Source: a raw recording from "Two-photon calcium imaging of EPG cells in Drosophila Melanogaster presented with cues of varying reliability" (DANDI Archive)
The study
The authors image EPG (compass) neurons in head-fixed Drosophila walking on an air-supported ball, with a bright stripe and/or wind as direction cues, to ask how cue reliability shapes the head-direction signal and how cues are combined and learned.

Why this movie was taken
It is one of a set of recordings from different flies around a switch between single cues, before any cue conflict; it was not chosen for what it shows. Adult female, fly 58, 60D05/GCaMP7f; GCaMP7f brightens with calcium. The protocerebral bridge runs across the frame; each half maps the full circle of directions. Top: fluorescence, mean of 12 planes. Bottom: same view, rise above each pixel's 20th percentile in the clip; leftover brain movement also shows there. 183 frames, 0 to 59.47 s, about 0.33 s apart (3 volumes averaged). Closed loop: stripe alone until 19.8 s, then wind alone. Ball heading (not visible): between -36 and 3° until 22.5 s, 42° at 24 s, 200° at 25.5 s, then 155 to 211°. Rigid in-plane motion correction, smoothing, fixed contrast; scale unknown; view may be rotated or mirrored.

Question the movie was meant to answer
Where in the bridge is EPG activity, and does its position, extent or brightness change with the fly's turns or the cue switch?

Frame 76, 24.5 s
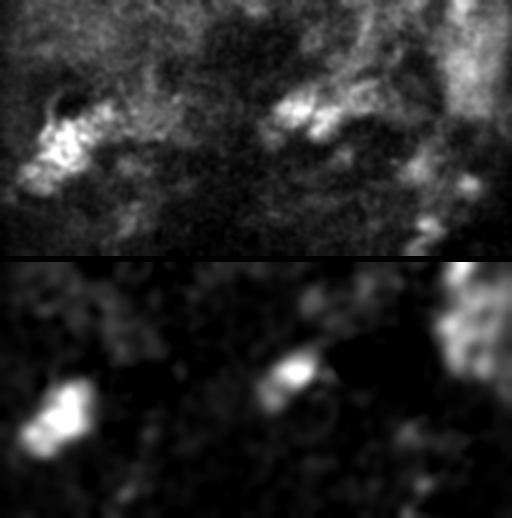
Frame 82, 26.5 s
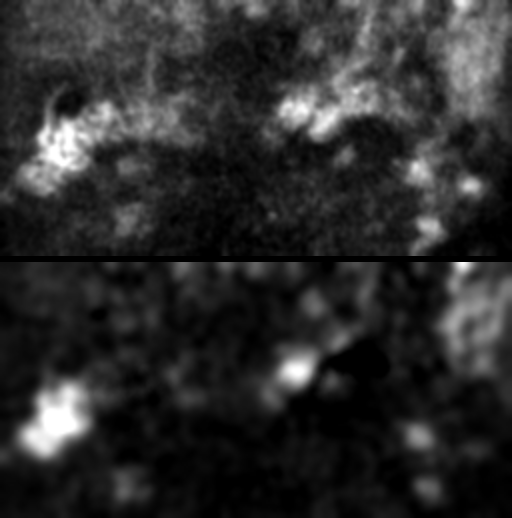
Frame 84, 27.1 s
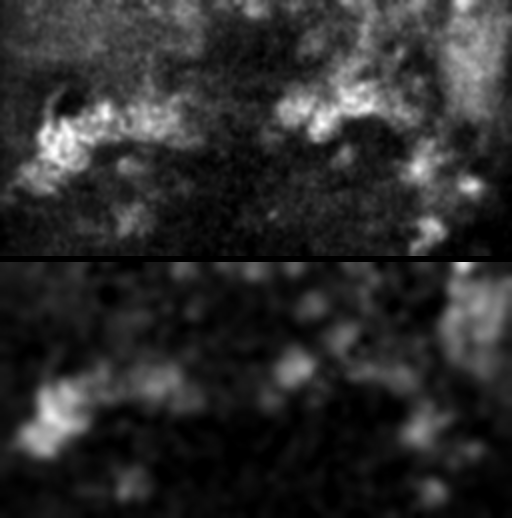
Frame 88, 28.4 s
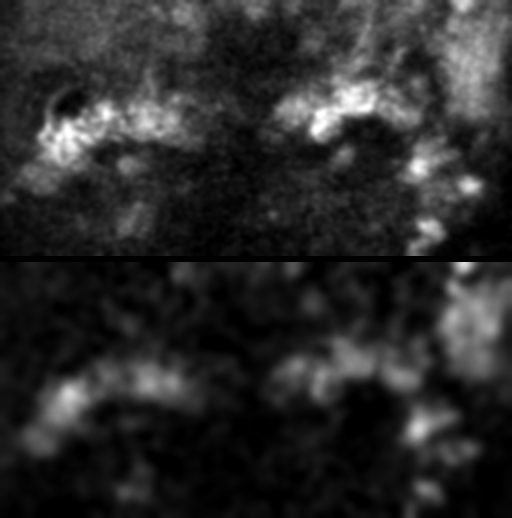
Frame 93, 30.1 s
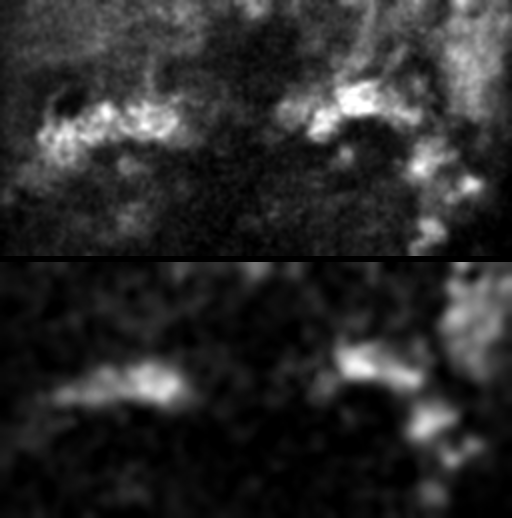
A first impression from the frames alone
The EPG bump is replaced by a rival about 170° away while heading is nearly steady, under wind alone. Seen: a compact bump at 26.5 s weakens. By 27.1-28.8 s both arches carry broad, multi-peaked activity. By 30.1-30.4 s the old sites are nearly silent and the new sites are strong in both halves. Recorded heading changed only about 15°. Established: the EPG ring normally holds one bump, and strong rival input can make it jump. Inference: no stripe was present and no turn called for this, so the ring may have been reset by wind, or have fallen back to a pre-turn memory, since the new site is close to the bump's position at about 21.6 s. Matched changes in both halves argue against tissue movement as the sole cause.

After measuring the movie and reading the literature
Compass signal flattens, then re-forms on opposite side
In one fly, a few seconds after a large turn, the brain's compass signal lost its peak for about two seconds and re-formed roughly 160° away while measured heading barely changed; it most likely slipped round the ring, and a similar slip occurred in the same fly while a visual stripe was present.

The cause of this event is not tested. That would need the ball and wind records at full rate and single imaging planes, and none is available here.

A fly's compass neurons normally hold one patch of activity on a ring, and the protocerebral bridge shows it once in each half. In this fly, after a turn of about 200° at 24 s, a sharp patch held one place until 26.5 s. By 30.4 s it was 160-170° away in both halves while recorded heading stayed within 18°. In-plane movement does not explain it. So the first reader saw a real change, in one event in one fly.

It was not a clean exchange of two rival patches. For about two seconds the ring was nearly uniform at steady mean activity, and this survived three other ways of scaling. The small peaks seen by eye mostly follow fixed brightness of the glomeruli. Glomeruli between the two places were brighter than any blend of old and new patterns, in both halves. Peaks then arrived in sequence and the patch moved on past its 'new' site. Against a simple slide, half-rises were not in sequence, the right half alone was not smooth, and the old site lingered to 29 s. A mixture also fits unscaled data well. Collapse and re-formation is as good a description as sliding.

Averaging three volumes cannot make a steady patch look flat for two seconds, though it blurs fast motion. Averaging planes hides z-movement. The one-minute excerpt limits any statement about how often this happens, and the event lies inside the scaling window, which was checked.

Wind is not required. The same fly slid about 220° in the first six seconds under the stripe, also through a flat phase. One of five other movies, fly 52 under the stripe, has a slip of about 155°, but there total activity fell and the ring was less flat. Three showed none and one turned too fast to judge. Flat frames occur in four of six movies, once for ten frames without a slip. The main fly's poor match between compass and heading is not unique among the six.

The likeliest account is ordinary: a weakly anchored compass flattened and slipped. Drift and larger shifts of the fly compass are in print (PMC5440168). The source paper was not found to describe this event, and its single-patch fit may discard such frames. What is left as possibly new is the near-uniform phase at steady mean activity, seen in one fly.

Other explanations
(a) Reset by wind: about 15%. For: wind alone for 7 s, second single-cue block. Against: slips also occur under the stripe, in this fly and in fly 52; B is not held. Not testable without wind angle. 
(b) Return to pre-turn memory: about 7%. For: B resembles the earlier pattern, r 0.91. Against: bump passes through B and continues. 
(c) Handover between two distant bumps: about 10%. For: mixture R2 0.75-0.88 on unscaled data and 0.54-0.88 away from glomerulus 8. Against: excess gap activity in both halves under four scalings. 
(d) Missed ball rotation, or z-motion: about 8%. For: heading known only every 1.5 s; no single planes. Against: matched halves, unchanged structure. Slow calcium decay may explain the lingering old site but not the rise in the gap.

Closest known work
Nearest: PMC5440168 (opened, passages): fly EPG bump drifts from heading in darkness, with 'larger, low frequency shifts' also credited to Seelig and Jayaraman 2015. Same: bump leaves heading without a matching turn. Left as new: a near-uniform ring at steady mean activity during the shift, seen in one fly, and shifts with a stripe in view. 
PMC10060160 (opened, passages): mouse; network gain covaries with reset speed, and drift grows in darkness. Different: mouse, cue shifts; here mean activity did not fall in the main event. 
PMC12321575 (opened, partly): the source. 
PMC9584540 (not opened): theory of multiple bumps. PMC8115876 could not be opened; Kim et al. 2017 on jumps versus gradual shifts was searched for and not found, so novelty is only partly checked.

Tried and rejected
Unscaled two-pattern mixture fitted well but was dominated by bright glomeruli and failed for the gap after scaling. Scaling dependence tested: the event lies inside the scaling window, so it was repeated with dF/F, with the event excluded, and with z-scores; flattening and gap excess held. In-plane motion rejected. Bright-spot artefact in right glomeruli 7-8: left half alone shows the shift through the gap. Wind as a necessary cause rejected. Fly 53 flags set aside as fast turns. Fly 58 as a uniquely poor compass: dropped.

